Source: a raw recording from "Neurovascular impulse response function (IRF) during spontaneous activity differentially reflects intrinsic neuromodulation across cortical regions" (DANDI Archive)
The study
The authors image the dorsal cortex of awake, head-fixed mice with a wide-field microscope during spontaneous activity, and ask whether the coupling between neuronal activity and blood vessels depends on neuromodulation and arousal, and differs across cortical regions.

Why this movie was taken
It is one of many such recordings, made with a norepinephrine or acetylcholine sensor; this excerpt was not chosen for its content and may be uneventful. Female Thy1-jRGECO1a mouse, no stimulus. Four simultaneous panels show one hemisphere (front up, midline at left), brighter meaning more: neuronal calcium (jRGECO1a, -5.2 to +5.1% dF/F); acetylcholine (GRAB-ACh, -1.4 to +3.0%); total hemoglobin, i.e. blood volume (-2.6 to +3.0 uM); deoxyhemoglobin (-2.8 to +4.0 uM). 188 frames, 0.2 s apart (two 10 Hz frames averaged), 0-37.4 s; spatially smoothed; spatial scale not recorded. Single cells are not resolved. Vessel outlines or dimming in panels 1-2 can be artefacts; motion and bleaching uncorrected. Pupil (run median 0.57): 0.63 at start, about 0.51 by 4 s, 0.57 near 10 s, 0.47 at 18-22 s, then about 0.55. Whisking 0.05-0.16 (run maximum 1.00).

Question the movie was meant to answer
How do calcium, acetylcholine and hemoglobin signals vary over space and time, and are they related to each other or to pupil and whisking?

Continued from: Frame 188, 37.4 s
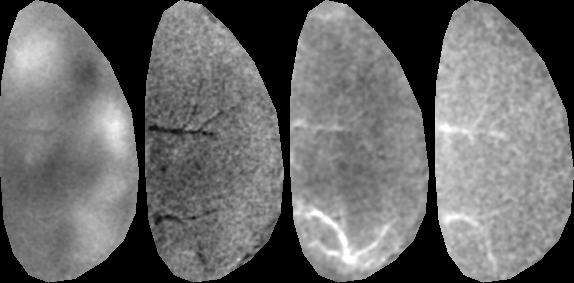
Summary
Excitatory Thy1 neurons and cortical vessels fluctuate together without a stimulus. Averaged over the hemisphere, blood volume follows calcium by about 0.6 s (r = 0.65 after detrending) and deoxyhemoglobin falls about 0.8 s after it (r = -0.75). At 0-0.4 s medial neurons burst, and blood volume rises about 0.6 s later, greatest over the same territory; deoxyhemoglobin then falls as inflow outpaces oxygen use. Most later activity circulates through lateral, probable barrel and frontolateral cortex, ending in regional silence (13.8, 18.0, 20.4, 24.4 and 36.4 s) and often returning abruptly across the hemisphere (12.6, 29.0, 31.2 s). Several cycles contract to a frontolateral focus (12.0, 14.6, 28.2, 32.6 s). Oxygenation swings almost wholly in common across the hemisphere: oxygenated blood clears the midline vein at 9.8 s, and deoxyhemoglobin re-accumulates there by 37.4 s. Local vascular responses are clearest early and at 24-29 s, when central cortex drains behind a full frontolateral region. GRAB-ACh starts moderately high, is highest at 4.0-4.4 s, peaks briefly again at 9.8 s, and is lower later, most clearly in medial-central cortex (27.6, 37.4 s). Because strong cycles continue while the pupil is narrowest (18-22 s), they do not require wide-pupil arousal.

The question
Partly answered. Calcium is the most regional signal: about 65% of its faster variance is shared across the hemisphere, against 77% for blood volume and 95% for deoxyhemoglobin. With that shared part removed, blood volume still follows calcium at the same site after 0.6 s (r = 0.27, above time-shifted controls), so weak local coupling rides on a strong global one. Some lateral bursts bring little or no extra local volume (4.8, 29.8 s). Global hemodynamic swings that vary with pupil are known from other work (PMC4922613), but here the neuronal swings can explain much of them. GRAB-ACh varies with pupil (r about 0.7), yet it is highest while the pupil is narrow (4.0-4.4 s), mirrors deoxyhemoglobin (r about -0.8; vessels -0.95), and follows local calcium without delay, as optical crosstalk would (PMC11177117). After removing both, little pupil relation survives beyond the first 3 s, and bleaching could add to late dimming, so release remains unproven. Whisking spans a small range, but its 1.5 s averages track calcium closely (r about 0.8). That fits small body movements driving spontaneous activity (PMC8802326), without proving direction. One short run cannot establish regional or neuromodulatory dependence of coupling.

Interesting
1. A frontolateral population pulses 0.4-0.8 s apart (10.8-12.0, 14.6-15.4 and 26.8-28.2 s), in several cycles while cortex just behind it falls silent. This could be local re-excitation with surrounding inhibition, or part of a travelling wave. I am fairly sure of the recurrence, unsure of the mechanism. Test with unaveraged imaging, local electrodes and focal silencing.

2. Deoxyhemoglobin sometimes turns before the largest burst (8.0, 15.8, 25.0 s), but smaller flashes or recovery from silence precede each turn, and calcium history alone predicts about 60% of its variance. Only near 25 s is the fall clearly earlier and deeper than predicted; vasomotion, breathing or blood pressure could add to it. Confidence in a true vascular lead is low. Test with lagged regression over many runs, respiration and pressure recording, and vasomotor blockade.

3. The posterior vessel tree is emptied at 0-0.6 s and again at 4.0-4.8 s, but strongly filled at 13.8, 27.6 and 37.4 s. Its trunk and lateral limbs change volume together (r = 0.92), yet only the trunk carries deoxyhemoglobin, so a vein and artery-like branches seem to share the change. Slow tone, pressure or focus drift could do this. Confidence is moderate in the trend, low in cause. Test with two-photon diameter and flow measurements alongside motion correction.

